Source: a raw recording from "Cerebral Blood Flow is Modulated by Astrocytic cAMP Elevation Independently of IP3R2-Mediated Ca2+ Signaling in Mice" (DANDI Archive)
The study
Astrocytes wrap the brain's blood vessels. The authors ask whether a rise in astrocyte cAMP changes vessel diameter, and whether this needs calcium release through the IP3 receptor type 2 (IP3R2). A bacterial adenylyl cyclase that makes cAMP under blue light (bPAC) was expressed in mouse cortical astrocytes by AAV.

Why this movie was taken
It is one of a set of recordings of knockout and wild-type mice given the same 1 s blue-light pulse. This one is an awake female IP3R2 knockout, 14 weeks, with bPAC in astrocytes. Somatosensory cortex is seen from above with a one-photon macroscope. Left: Pink Flamindo fluorescence in astrocytes (brighter when cAMP rises); vessels are dark and single cells are not resolved. Right: smoothed change from the first 18 s, -12% (black) to +12% (white), mid-grey none. Blue light is on from 18.9 to 19.9 s; the even flash then is light leaking into the camera. Each frame averages 4 raw frames (0.8 s per frame); the clip is an excerpt, 0 to 119.2 s. Motion and bleaching are not corrected; blood volume, movement and bleaching also change brightness. Scale not recorded; the picture may be rotated or mirrored.

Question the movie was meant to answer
Does the astrocyte cAMP signal change after the blue-light pulse in a mouse lacking IP3R2, and if so when, where and for how long?

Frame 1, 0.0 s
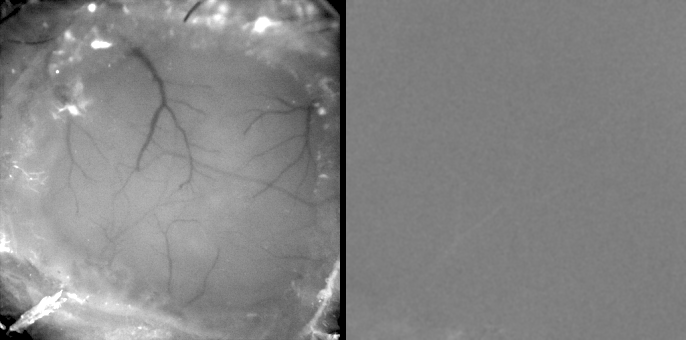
Cortical astrocytes in this awake mouse are at rest, before any light has driven bPAC. They fill the tissue between vessels and wrap the vessels with endfeet, so their second messengers are well placed to influence vascular smooth muscle and pericytes. Astrocyte cAMP normally reflects a balance between adenylyl cyclases, driven for example by noradrenaline, and phosphodiesterases that break it down. bPAC adds a light-gated source that bypasses the receptors. IP3R2, the main route for calcium release from astrocyte endoplasmic reticulum, is missing here, so the pulse can test whether cAMP still rises without that route; whether vessels then respond is the wider question.

Pink Flamindo gives a diffuse glow across the cortex, the pooled signal of many astrocytes, while the branching surface vessels stand out dark because blood absorbs light and lacks the sensor. The very bright patches at the window margin are probably not sensor signal from healthy cortex.

The change map is almost uniformly neutral, so cAMP shows no departure from its baseline average. A faint lighter line follows a thin vessel, more likely a small difference in vessel diameter, blood content or brain position than a cAMP rise confined to that line.

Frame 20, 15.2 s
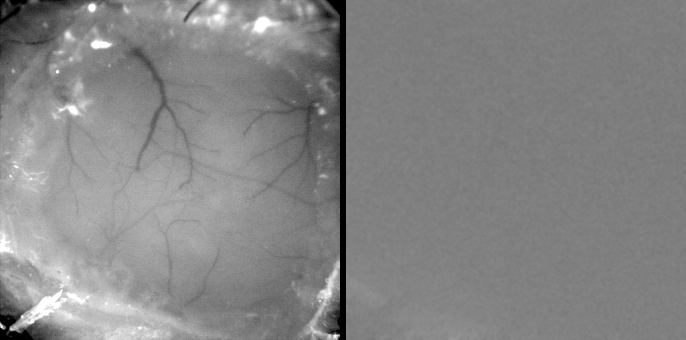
Astrocyte cAMP stays at its resting level through this stretch, as expected with bPAC still in the dark: the Pink Flamindo signal across the cortex ends where it began, with no patch that brightens and holds. Synthesis and breakdown of cAMP are probably balanced, and any spontaneous noradrenaline-driven change in this awake mouse is too small or too local to show.

What does fluctuate is most likely blood. The whole cortex swings by about half a percent either way and does not settle: it dims at 2.4, 6.4 and 8.8 s and brightens at 4.8 and 11.2 s. The main branching vessel darkens whenever the tissue dims and lightens whenever it brightens, without moving sideways, as small swings in blood content or vessel tone would produce. The window margin flips between lighter and darker on its own schedule, more likely from motion there than from signalling.

These swings cancel over 15 s, so the cortex gives a steady baseline; a response to the pulse should exceed them and outlast the flash.

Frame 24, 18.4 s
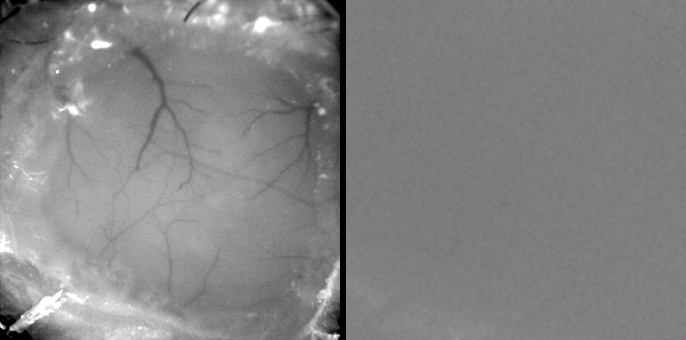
Astrocyte cAMP remains at its resting level up to the edge of the blue-light pulse. Pink Flamindo across the cortex stays within its earlier half-percent fluctuations, and the even flash has not yet appeared, so bPAC has still had no visible drive.

The one structured change belongs to a vessel: the main branching vessel lightens faintly at 16.8 s, stays light at 17.6 s and is back to baseline at 18.4 s. It follows the vessel rather than standing out in the astrocyte-filled tissue, which brightens only about 0.3% with it, and the vessel keeps its place. A brief drop in blood content or slight loss of tone is therefore likelier than a sideways brain shift or a cAMP rise, though a small focus change is not excluded. In awake mice, vessel tone is known to fluctuate spontaneously on this timescale.

This vessel flicker occurs without bPAC activation, so a similar brief, faint line after the pulse would not by itself show a vascular response to cAMP.

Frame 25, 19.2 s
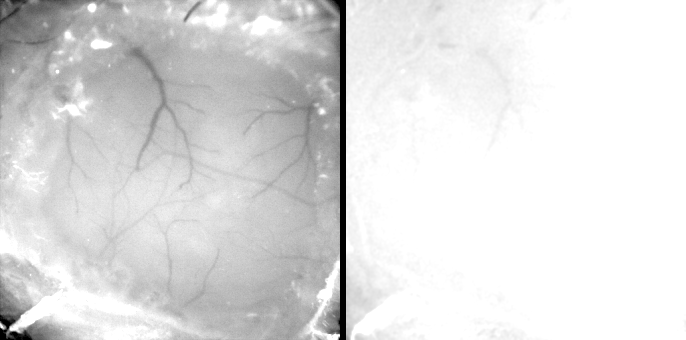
The blue light has now reached the astrocytes, so bPAC should be starting to make cAMP from ATP, but this frame cannot show that. The whole field brightens in one 0.8 s step, including the bright window margin that is unlikely to be healthy cortex. That fits blue light leaking into the camera, and the change map is saturated across most of the cortex, hiding any early Pink Flamindo rise.

The main branching vessel brightens slightly less than the surrounding tissue. Haemoglobin absorbs blue light strongly, so blood probably returns less of the leaked light; this is not evidence of dilation. The somewhat weaker brightening on one side probably reflects uneven light rather than uneven cAMP production.

In other work, bPAC stays active for seconds to tens of seconds after illumination ends, so synthesis should outlast the pulse. The test is whether the Pink Flamindo signal stays above baseline once the flash has gone.

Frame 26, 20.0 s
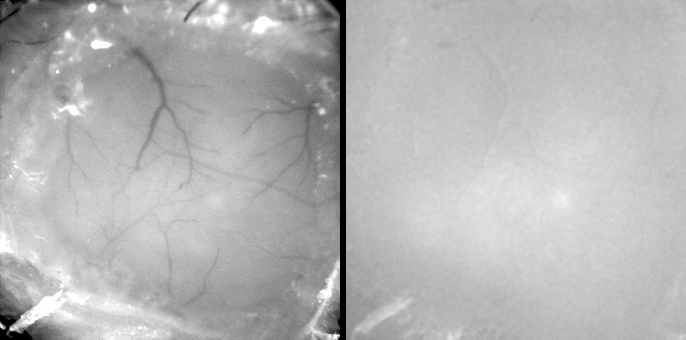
Astrocytes probably already hold more cAMP, in a cortex lacking IP3R2. With most of the flash gone, Pink Flamindo is about 8% above baseline in a broad central region, 10% in a small brighter focus and 5 to 6% toward the edges, well beyond the earlier fluctuations. The flash instead favoured one side, so leaked light alone explains this pattern poorly. Higher bPAC or sensor expression, or more blue light reaching that tissue, could make the centre respond most.

The window margin is also raised, so part of the uniform excess may be residual flash caught in this averaged frame; the size of the cAMP rise cannot yet be read. A rise this early would fit direct synthesis by bPAC, which needs no calcium release.

The main vessel and a neighbouring thin vessel have just shifted sideways, by about 3% of the main vessel's width, which gives their walls faint opposite edges. This was absent before the pulse. The mouse may be reacting to the light; the vessels do not lighten overall, so no vascular response can be claimed.

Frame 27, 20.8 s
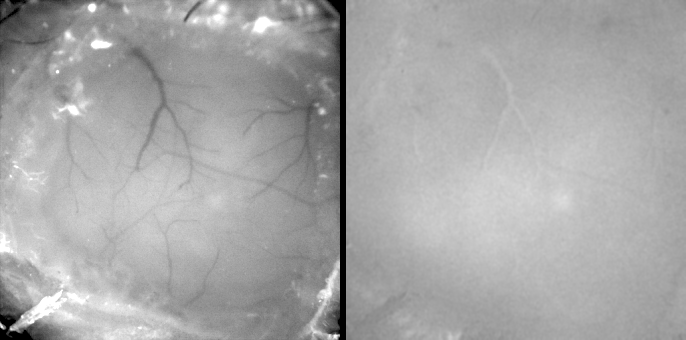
Astrocyte cAMP is now raised with the blue light fully off, so the response outlasts the flash and occurs without IP3R2. Pink Flamindo is still about 7% above baseline in the broad central region and about 1.5% higher again in the small focus. The outer cortex and window margin have lost about 2 percentage points since 20.0 s, and the bright strip at the margin is no longer raised, which supports some leaked light in the earlier frame. The outer cortex nevertheless keeps an excess above 3%, so the central surplus of about 3.5 points is the safer evidence for cAMP. bPAC probably keeps making cAMP in the dark, faster than phosphodiesterases remove it, though a single dark frame cannot show whether the level is still rising.

The main vessel is lighter than before, but only as much as in the flicker before the pulse. The tissue around it and the neighbouring thin vessel is also displaced, now by about 4% of the main vessel's width. Movement after the pulse, perhaps with a brief fall in blood content, is likelier than a constriction driven by cAMP.

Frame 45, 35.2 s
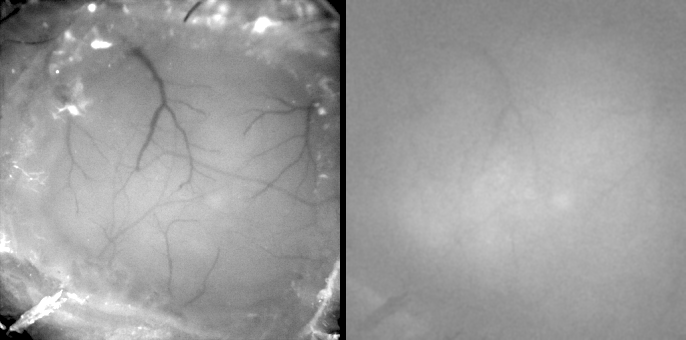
Astrocytes in the central cortex keep their cAMP raised for at least 15 s after the light ends, so this IP3R2 knockout sustains a response that long outlasts the pulse. Pink Flamindo there is nearly flat, mostly 6 to 7.5% above baseline, and is about 6% at 35.2 s. A brief step to 8% at 25.6 s lifts the whole cortex, so it is not a cAMP peak. Lingering bPAC activity balanced against phosphodiesterases probably holds this plateau. Bleaching would dim the signal, so it cannot explain the excess.

The outer cortex falls from about 3% to 1.6% by 24.0 s and then holds, so the central surplus grows to about 5 points. That early fall accompanies the displaced tissue sliding back, so part of the early outer excess was probably movement or blood; weaker expression or less blue light could explain the low edge that remains.

The main vessel's lighter line has gone by 23.2 s, so no narrowing persists. The vessel then looks darker for most of the stretch, least at 25.6 s, while its width stays within a few percent. Sensor-free blood amid brighter astrocytes would look like this, so it is not evidence of dilation.

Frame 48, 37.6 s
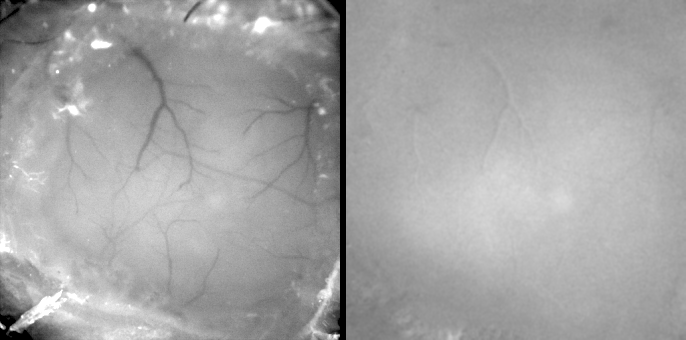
Central astrocytes still hold raised cAMP nearly 18 s after the light ended: the Pink Flamindo excess in the broad centre and small focus changes little, so bPAC output and phosphodiesterase breakdown probably remain close to balance.

The new event is most likely movement of the brain. The main vessel's faint dark trace disappears at 36.0 s, then at 37.6 s the vessel shows paired light and dark edges. A thin vessel farther out and structures at the window margin change at the same moment. A sideways shift gives opposite edges like this, whereas dilation or constriction should change both walls in the same sense. This awake mouse may have begun to move, though its behaviour is not shown.

The outer cortex also brightens slightly by 37.6 s, softening its contrast with the centre. Less blood in the tissue or a change of focus could do this; a noradrenaline-driven cAMP rise with arousal is possible, but would need to persist after the movement.

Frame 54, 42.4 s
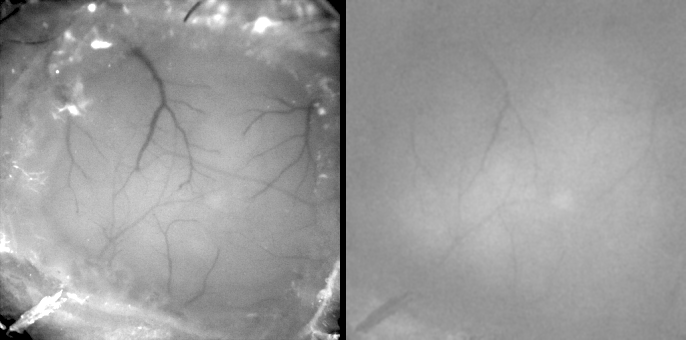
Central astrocytes keep cAMP above baseline about 22 s after the light ended: the Pink Flamindo excess eases from about 7% at 38.4 s to 5% at 42.4 s. The outer cortex loses about 1.5 points over the same time and the central surplus stays near 4 points, so most of this dimming is shared and probably blood or movement rather than cAMP clearance. The outer brightening fades unevenly within about 4 s. In other work, astrocyte cAMP rose only after noradrenergic fibres were driven for 10 s or more (PMC6981284), so so brief a change is unlikely to be a noradrenaline-driven cAMP rise.

The brain stays displaced throughout, at 42.4 s as much as at 41.6 s. At 42.4 s the main vessel, its branches and thin vessels across the centre all turn dark together within one 0.8 s frame, while the tissue dims by about one percent. Because position did not change, a sideways shift does not explain it. More blood in vessels of all sizes, as movement can bring, or a focus change would; vessel width changes too little to show dilation.

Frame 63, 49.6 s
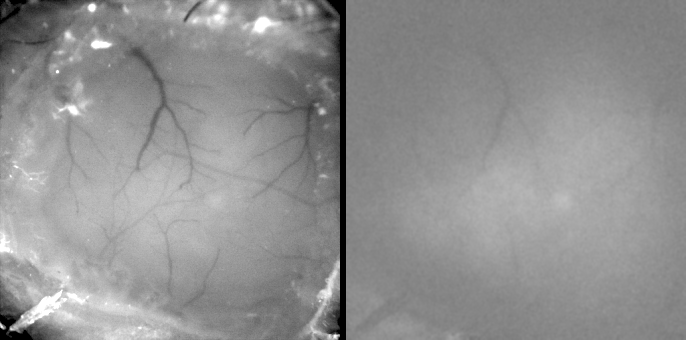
Central astrocytes still hold extra cAMP almost 30 s after the light ended, but the level is now probably falling. The Pink Flamindo excess in the broad centre drops from about 5.6% at 44.8 s to 3.7% at 49.6 s, which fits phosphodiesterases outpacing fading bPAC output. The outer cortex dims too, from about 1.5% to 0.4%, so bleaching or more blood accounts for roughly half of the central loss. The centre still stands about 3 points above its surroundings and the small focus keeps its full 1.4% lead over its neighbours, so a local cAMP excess remains.

The vessels do not hold the strong darkening of 42.4 s: it halves within 0.8 s and is almost gone at 44.0 s, as the tissue around the main vessel slides back into place. A moderate dark trace returns along that vessel from 45.6 s and persists with small fluctuations to 49.6 s, now with almost no displacement. Since the astrocytes around it are still brighter than at rest, sensor-free blood would look relatively dark; extra blood may add to this, but vessel width gives no clear dilation.

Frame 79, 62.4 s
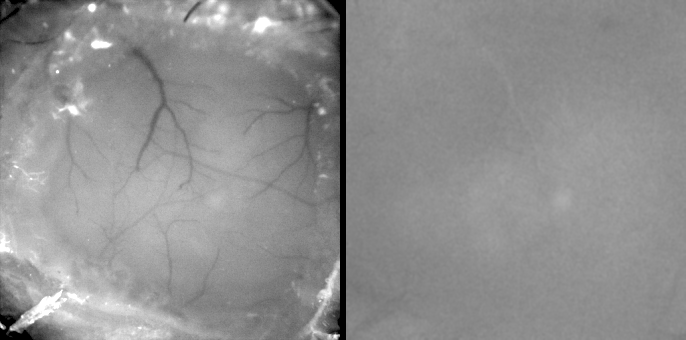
Central astrocytes are now losing most of their extra cAMP, about 40 s after the pulse. The broad Pink Flamindo excess falls from 3.7% at 49.6 s to 2.9% at 57.6 s while the outer cortex stays near 0.5%. That shrinking contrast strengthens the case for real cAMP clearance over uniform bleaching or a general rise in blood. bPAC activity has probably decayed, leaving phosphodiesterases to break down what remains. From 59 s the outer cortex brightens to about 2% as the tissue moves, so the very small contrast at 60 to 62.4 s overstates the clearance.

The small focus keeps a steady lead of about 1.4% over its immediate neighbours while the broad excess fades. Astrocytes there may express more bPAC or sensor, hold cAMP high enough to saturate the sensor, or clear it more slowly.

The main vessel's dark trace weakens with the tissue signal and is nearly absent by 58.4 s. The main and neighbouring thin vessels then shift sideways at 59.2 s and turn slightly light at 60 to 62.4 s, no more than in the flicker before the pulse, so movement with a little less blood is likelier than lasting narrowing.

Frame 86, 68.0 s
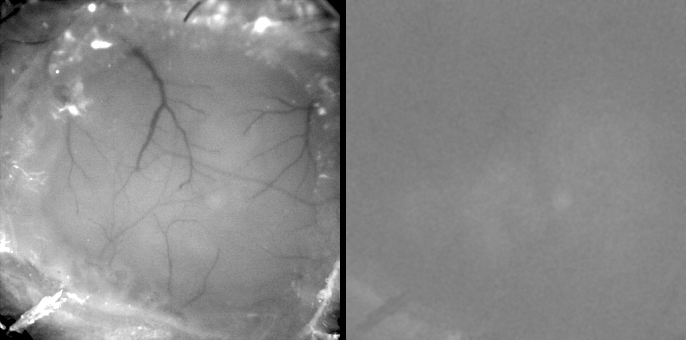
Central astrocytes probably still hold a small remnant of extra cAMP about 48 s after the light ended. Pink Flamindo stays 1 to 1.4% above baseline in the broad centre, with weak excess on one flank and a clearer one in the small focus, while the outer cortex lies close to its baseline. From 64.0 to 68.0 s the centre stays about one point above the outer cortex, so any further clearance by phosphodiesterases is too slow to separate from flicker. The focus begins to lose its lead over its neighbours, from about 1.3 to 1.2%.

Most of the dimming comes earlier, as a drop of about 0.8 points across centre and outer cortex together between 62.4 and 63.2 s. Astrocytes clearing cAMP gradually would not be expected to do this; the displaced tissue slides back at the same moment, so movement or returning blood is likelier.

The main vessel loses its lighter line in the same step and then shows only faint, intermittent dark traces, so no narrowing persists. The window margin brightens from about 66.4 s, probably through movement there.

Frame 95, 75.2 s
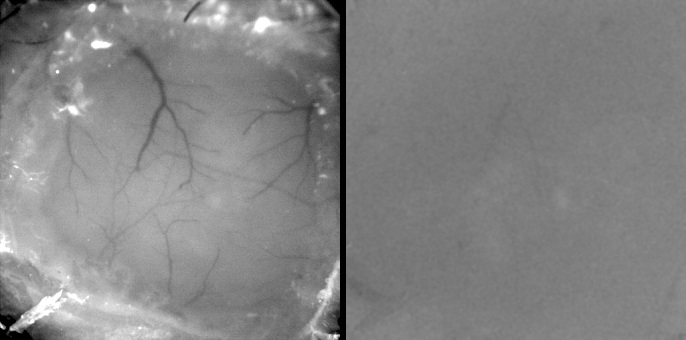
Astrocyte cAMP is probably close to rest in most of the cortex, about 55 s after the light ended. The broad Pink Flamindo excess can no longer be separated from the outer cortex from about 70 s, and only the small focus clearly remains, its lead over its neighbours down to about 0.9% at 75.2 s. This fits phosphodiesterase clearance finishing last where cAMP or sensor signal was highest.

The main event is vascular or mechanical. Structures at the window margin shift at 69.6 to 70.4 s, suggesting movement. At 71.2 s the main vessel, its branches and a thin neighbour turn light, before the tissue slides sideways at 72.0 s and the whole cortex brightens by 1 to 2%. The lines fade through 73.6 s and are faintly dark by 75.2 s. The main vessel loses about a tenth or more of its contrast, well beyond the flicker before the pulse, while its width hardly changes, so a brief fall in blood content or a focus change fits better than narrowing or a sideways shift. In other mice, large draining veins lose haemoglobin early when running starts (PMC11931294). The quick reversal, without a matching local rise in the centre, argues against renewed cAMP synthesis, and so late a change is weak evidence for a bPAC-driven vessel response.

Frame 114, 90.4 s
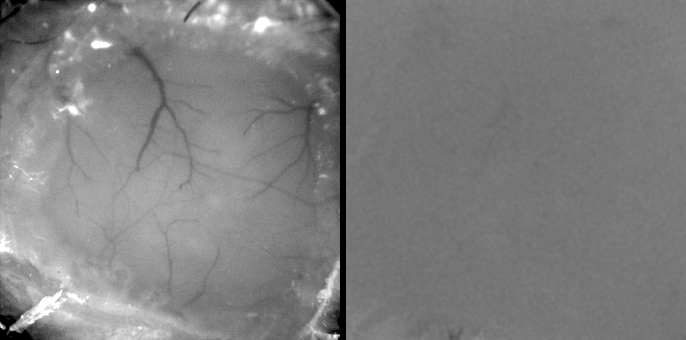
Astrocyte cAMP is nearing rest even where it lingered longest, about 70 s after the light ended. The small focus of Pink Flamindo excess falls to half its early lead over its neighbours by about 81.6 s and to about 0.3% by 90.4 s, too faint to see easily but not yet gone. It fades by degrees without renewed brightening, which fits phosphodiesterases clearing the last of the bPAC-made cAMP. In this IP3R2 knockout, the response therefore looks like a slow, self-limiting transient.

The cortex as a whole also ends slightly darker than at 80.0 s, at or just below baseline. Because centre and outer cortex dim together, bleaching or more blood is likelier than cAMP falling below rest; either could also hide a small remnant.

As the tissue around the main vessel shifts at 76.0 s and then partly returns, that vessel turns light again from 76.8 to 78.4 s and has lost the line by 79.2 s, apart from faint flickers afterwards. Its contrast falls by up to a tenth while its width hardly changes, so a brief fall in blood or a focus change is likelier than narrowing, and no lasting vascular change is seen.

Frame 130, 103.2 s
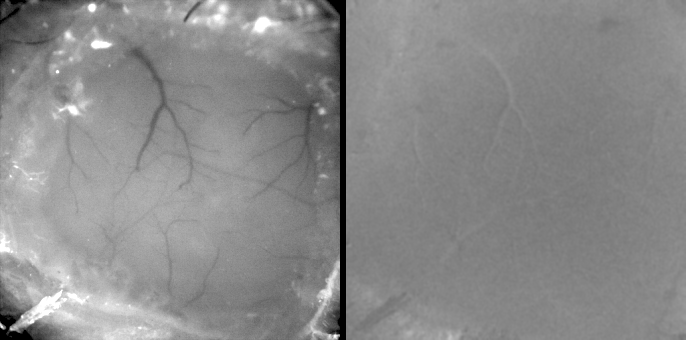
Astrocyte cAMP stays near rest, over 80 s after the pulse: from 91.2 to 101.6 s Pink Flamindo is almost even across the cortex, drifting to about 1% below baseline, and the broad central excess does not return. The small focus loses its last trace, about 0.2%, by roughly 99 s. That supports the earlier reading that the bPAC-made cAMP has been cleared without a lasting second phase.

The main vessel lightens for one frame at 100.0 s. Then a thin central vessel turns light at 101.6 s, and at 102.4 to 103.2 s the main vessel, its branches and a thin vessel on one flank follow while the cortex brightens. The outer cortex gains about 2 points and the centre little more than 1, the reverse of the bPAC response, so renewed cAMP synthesis is unlikely. The tissue around the main vessel is displaced at the same time, by about 4% of that vessel's width. Less blood in many vessels would lighten vessels and tissue together, much as at 72.0 s, but a focus change during movement could mimic it. Its recurrence so late makes spontaneous, behaviour-linked change likelier than a delayed effect of cAMP.

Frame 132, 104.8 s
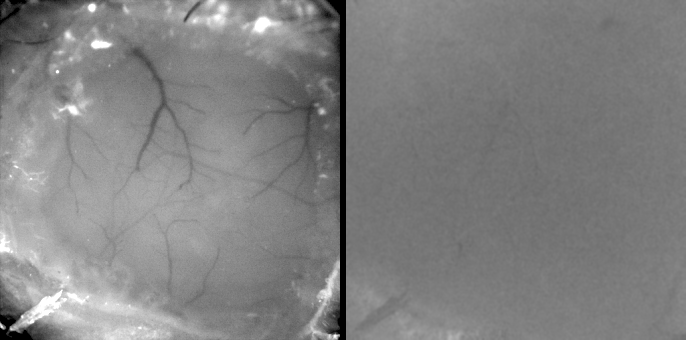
The vessels and tissue return from their brief excursion, while astrocyte cAMP stays near rest. The main vessel, the thin flank vessel and the thin central vessel lose their light lines within 1.6 s, and the cortex dims by a little over one point: the centre to about 1% below baseline, the outer cortex to about its baseline, with one outer region still slightly bright. Phosphodiesterases took tens of seconds to clear the bPAC-made cAMP, so a fall this fast is unlikely to be cAMP breakdown. Neither the central Pink Flamindo excess nor the small focus is uncovered as the tissue dims.

Returning blood could darken vessels and tissue together, but the vessels do not change in step. At 104.0 s the thin central vessel has mostly lost its line and one branch of the main vessel is faintly dark, while the trunk and other branch are still light. Opposite signs in neighbouring branches show that displacement contributes; the tissue is still shifted at 104.0 s and about halfway back at 104.8 s. This weakens the case for narrowing alone.

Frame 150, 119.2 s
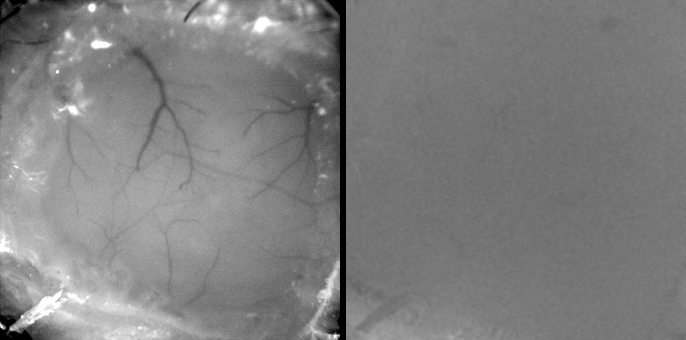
Astrocyte cAMP shows no second rise by the end of the clip, about 99 s after the pulse. Pink Flamindo stays even and slightly below baseline, and neither the central excess nor the small focus returns. The centre, once the brightest region, is now about 1.2% below baseline against 0.5% in the outer cortex. Uncorrected bleaching or more blood could cause this, so it does not show cAMP below rest and could hide a small remnant.

The vessels show no sustained change. The main and thin central vessels darken faintly at 106.4 to 107.2 s and lighten at 108.0 s, swings like those before the pulse. From 109.6 s the main vessel carries faint light and dark edges that ease only slowly, because the tissue around it stays displaced by 1 to 3% of its width, and the window margin briefly darkens at 109.6 s.

Overall, this knockout shows a probable cAMP transient: early onset, strongest centrally, near-plateau for about 15 to 20 s, half gone about 30 s after the pulse, then slow clearance. IP3R2 is therefore not required for it, though one animal cannot show whether its size or duration differs from wild type.

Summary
Astrocytes between and around cortical vessels set their cAMP by balancing synthesis against phosphodiesterase breakdown; bPAC adds a light-driven source. Through 18.4 s Pink Flamindo held near baseline, with half-percent swings in which vessels darkened as tissue dimmed, as blood would cause. Leaked light hid the onset at 19.2 s. By 20.8 s, in the dark, the signal was about 7% above baseline in a broad central region and 8% in a small focus. The centre stayed near that level to about 35 s, was clearly falling from the mid-40s and had halved by about 52 s. The broad excess could not be separated from the outer cortex from about 70 s; the focus faded to nothing between about 90 and 99 s. Lingering bPAC activity followed by phosphodiesterase clearance probably explains this course. No second rise came by 119.2 s, when the cortex was about 1% below baseline, perhaps from bleaching or blood. The tissue around the main vessel slid sideways by a few percent of that vessel's width in repeated bouts, the first with the pulse, and vessels lightened or darkened briefly. Vessel width stayed within a few percent, and no sustained vascular response appeared.

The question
Largely answered for this animal. Yes, astrocyte cAMP probably rises after the pulse without IP3R2. The excess is suggested at 20.0 s and clearer at 20.8 s, once the flash is gone. It is strongest in the central cortex and focus, about 5% at 42.4 s, and lasts roughly 50 s broadly and 70 to 75 s in the focus. Exact onset is hidden by the flash, and the end is blurred by movement, blood and a slightly low final baseline. A second recording of the same mouse shows the same central region and focus, and three other knockout recordings and one wild-type recording show central rises of similar size (about 7 to 9%) and comparable decline, but so few recordings cannot show whether the knockout changes size or duration. Blue light acting on the sensor is an unlikely cause of the lasting signal: cells with Pink Flamindo alone brightened little (PMC5544736), and photoactivation of R-GECO1, another mApple-based sensor, decays with a half-life under 1 s (PMC3586699).

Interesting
1. A small focus starts about 1.5% brighter than its neighbours, keeps that lead until about 62 s while the broad excess fades, then loses it over some 35 s. It recurs at the same place in the other recording of this mouse, so it is a fixed local property: more bPAC or sensor, a locally saturated sensor, or slow clearance. The focus is clear; its cause is uncertain. Two-photon imaging, expression mapping and phosphodiesterase inhibition could separate these.

2. The signal holds for 15 to 20 s and takes about 30 s to halve after a 1 s pulse, slower than the 10 s half-time of cAMP-gated currents after a 50 ms flash in bPAC neurons (PMC8522238). Lingering bPAC, slow breakdown or sensor saturation could do this; I am fairly confident the plateau reflects cAMP. Graded pulses, phosphodiesterase inhibitors and sensor-only animals would test it.

3. Bouts of tissue displacement (20, 37, 59, 72, 76 and 103 s) come with brightening that is relatively strong in outer cortex, opposite to the bPAC pattern, and sometimes with lighter vessels. The first begins with the pulse and probably inflates the early outer signal, which falls within 4 s. Movement with a brief fall in blood is likeliest, with focus change a strong rival; confidence is moderate. Behavioural tracking, motion correction, a cAMP-insensitive reference and direct diameter measurements would help.

